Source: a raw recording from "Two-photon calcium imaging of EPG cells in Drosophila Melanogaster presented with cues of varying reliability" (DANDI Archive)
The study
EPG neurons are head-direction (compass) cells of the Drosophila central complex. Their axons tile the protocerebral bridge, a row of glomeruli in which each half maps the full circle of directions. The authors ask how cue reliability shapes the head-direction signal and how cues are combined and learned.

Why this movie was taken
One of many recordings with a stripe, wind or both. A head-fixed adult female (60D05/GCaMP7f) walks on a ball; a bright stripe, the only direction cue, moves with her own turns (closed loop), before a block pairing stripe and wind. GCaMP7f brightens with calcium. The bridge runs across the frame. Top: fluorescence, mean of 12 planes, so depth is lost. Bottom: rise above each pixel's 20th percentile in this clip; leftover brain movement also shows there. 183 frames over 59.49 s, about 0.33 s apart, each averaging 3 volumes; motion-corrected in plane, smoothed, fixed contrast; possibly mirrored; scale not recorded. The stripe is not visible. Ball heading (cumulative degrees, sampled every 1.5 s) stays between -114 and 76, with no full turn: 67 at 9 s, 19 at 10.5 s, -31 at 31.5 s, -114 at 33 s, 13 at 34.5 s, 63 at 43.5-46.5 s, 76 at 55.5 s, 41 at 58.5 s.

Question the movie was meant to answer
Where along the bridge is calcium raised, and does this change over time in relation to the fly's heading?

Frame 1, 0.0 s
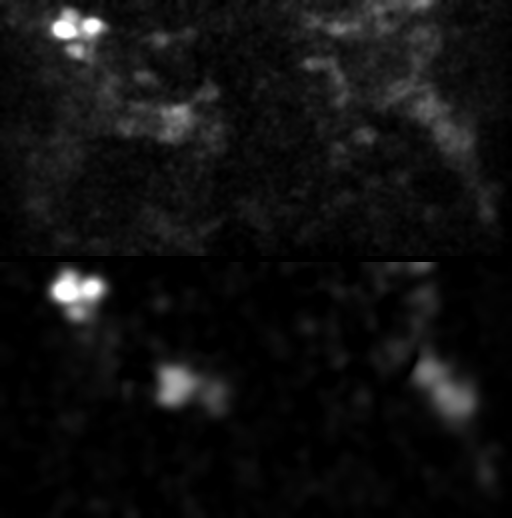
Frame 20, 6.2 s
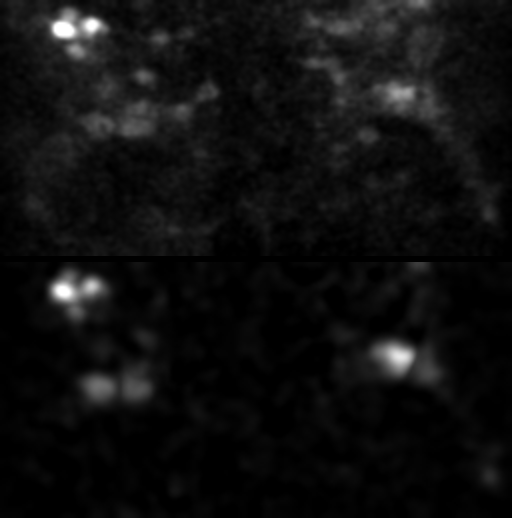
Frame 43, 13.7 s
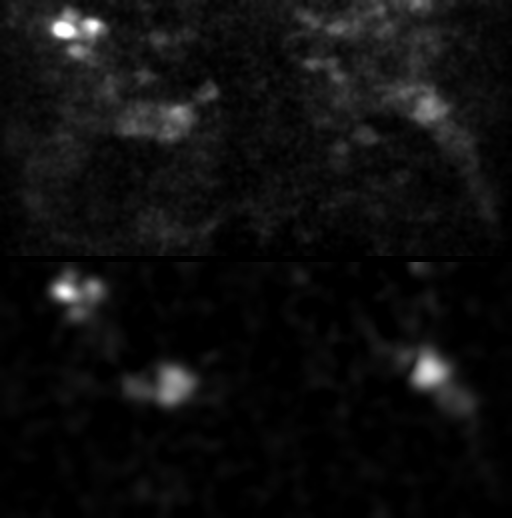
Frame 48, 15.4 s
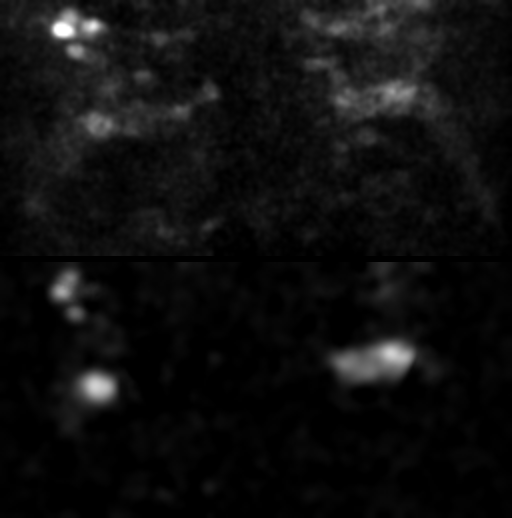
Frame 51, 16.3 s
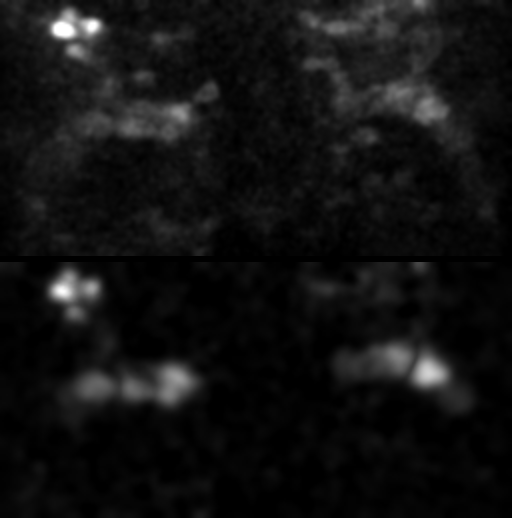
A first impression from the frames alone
The EPG bump moves farther than the fly turns, about 1.4 degrees per degree. The notes' whole-clip regression gives about 1.4 degrees of bump per degree of heading, and a similar measurement in another fly with the same kind of cue gave about 1.0. Single turns agree: about 90 degrees of bump for 77 of heading at 53.0-55.6 s, and about 55 for 35 between the 76-degree hold and 58.5 s. The bump should match rotation one to one when a closed-loop stripe anchors it. A gain above one would mean that turning signals over-drive the ring, that visual correction is weak in this fly, or that the stripe moved with a different gain from the ball. Unequal glomerulus spacing and unsampled turns could also inflate it.

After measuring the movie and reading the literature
Fly compass moves further than fly turns
In one of six one-minute recordings, a fly's internal compass signal clearly moved about 1.5 degrees for each degree the fly turned within a partial range of headings; the cause is undecided, and two other flies that turned through several full circles did not show it.

EPG cells hold a bump in each half of the bridge. If a stripe anchors it, the bump must go round exactly once per full turn, but over part of a turn it need not move degree for degree. The deciding test, full turns at full rate with the logged stripe, could not be run: this fly never turned fully.

The excess ratio is clear in 1 of 6 clips. Twelve decoders gave 1.38-1.73 at the best lag, with intervals excluding one; each bridge half agreed. 25 of 25 windows exceeded 1.1, and both parts of the clip repeat it. Slow samples give 1.7-2.2, and two several-second holds about 43 degrees apart are 93 degrees apart on the ring. Against this, 1.5 s differences give only 1.21, zero lag 1.19-1.47, and headings below 25 about 0.9-1.3. Blurring the bump, as a smoothed heading trace would require, spoils the correlation.

The cause is undecided. My first draft preferred a map that closes after one turn but is stretched where the fly spent its time. In-sample BIC favours it, but predicting held-out blocks favours a constant gain in 4 of 6 decoders, with one tie and one loss. A constant gain is therefore a serious rival. What remains for the map is the falling local ratio and the lack of drift between halves of the clip. Residuals also depend on the last turn by 5-9 degrees, probably lag.

Could the movie itself have produced it? Averaging 12 planes merges depth, and I assumed 45 degrees per glomerulus. Random widths shared by both halves kept the slope at 1.39-1.88 for moderate unevenness; very uneven widths reached 1.1 or less in 4.5% of draws. So geometry is unlikely to make the whole excess but could make the heading-dependence. The excerpt matters more: 59 s selected for turning, mostly at 10-76 degrees, shows a partial arc only.

The other clips give 0 of 5 clean repeats. Fly 39 has 1.00, fly 41 1.00 in a poor fit with slips, fly 31 in wind 0.86-0.88. Fly 31 with both cues is possible at 1.44-1.66 but poorly tracked; fly 47 drifts while still. I claim nothing about flies in general.

The source passages measure constancy of offset, not degrees per degree; figures were unavailable. The nearest paper opened, PMC5328262, describes a 270-degree world stretched over the ring; the panorama here is 360 degrees. What is left as new is small: one fly's excess ratio. Closed mapping predicts slopes below one between about 120 and 220 degrees; over-driving predicts more than one everywhere.

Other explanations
1. Over-driven ring, constant gain about 1.5 with weak visual correction: about 25%. For: better held-out prediction in 4 of 6 decoders, both clip halves agree. Against: no offset drift in 59 s; ratio varies with heading. No full turn, so not excluded.

2. Glomerular geometry, scaling, light bleed or mean projection as the main cause: about 20%. Against: both halves agree; random width changes (log SD 0.15 and 0.3, shared by both halves) leave the slope at 1.52-1.75 and 1.39-1.88; only very uneven widths (0.5) reach 1.1 or less, in 4.5% of draws. For: the same changes could make the apparent heading-dependence, which was not tested; the dorsal planes are merged.

3. Heading under-read or smoothed, or different stripe gain: about 12%. Smoothing long enough to give slope one drops |r| from 0.97 to 0.81. Stripe position was not available to check cue gain.

4. Heading sampled every 1.5 s: about 5%; holds and slow samples show the largest ratio.

5. Noise or chance drift: about 3%.

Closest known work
Nearest opened: PMC5328262 (passages), a model recounting Seelig & Jayaraman, where a 270-degree visual world is mapped by plastic weights onto the whole EPG ring. Same: more ring than visual angle. Differs: set by the arena; here the panorama is 360 degrees. Left as new: only an excess ratio in one fly's clip, with no established cause.

PMC9286743 (passages): model of gain-one integration, citing imperfect fly integration in darkness. PMC5440168 (passages): bump follows heading in darkness with drift. PMC11349202 (passages): modelled visual mapping. PMC12724720 (passages): offset consistency, no slope in the passages read.

Not available: PMC6320684, PMC4704792, PMC8115876, PMC7753972; earlier reports there are not excluded.

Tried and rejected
Rejected as sole cause: decoder choice, either half alone, or the -114 excursion; heading smoothing and linear drift. Moderate glomerular width error does not remove the excess.

Hysteresis: residuals are +6 to +9 degrees after positive turns and -5 to -7 after negative turns. A small history effect exists, in the direction a residual lag would give; so I withdraw my first draft's 'no hysteresis'.

Closed map as clearly better: rejected by cross-validation. In other movies the closed map predicts best in 2 of 5 (flies 41 and 39, by 1-2 degrees); free gain is best in 3 of 5. Fly 47 discarded for drift. Nine literature searches showed no published slope for this arena in the returned titles and openings.

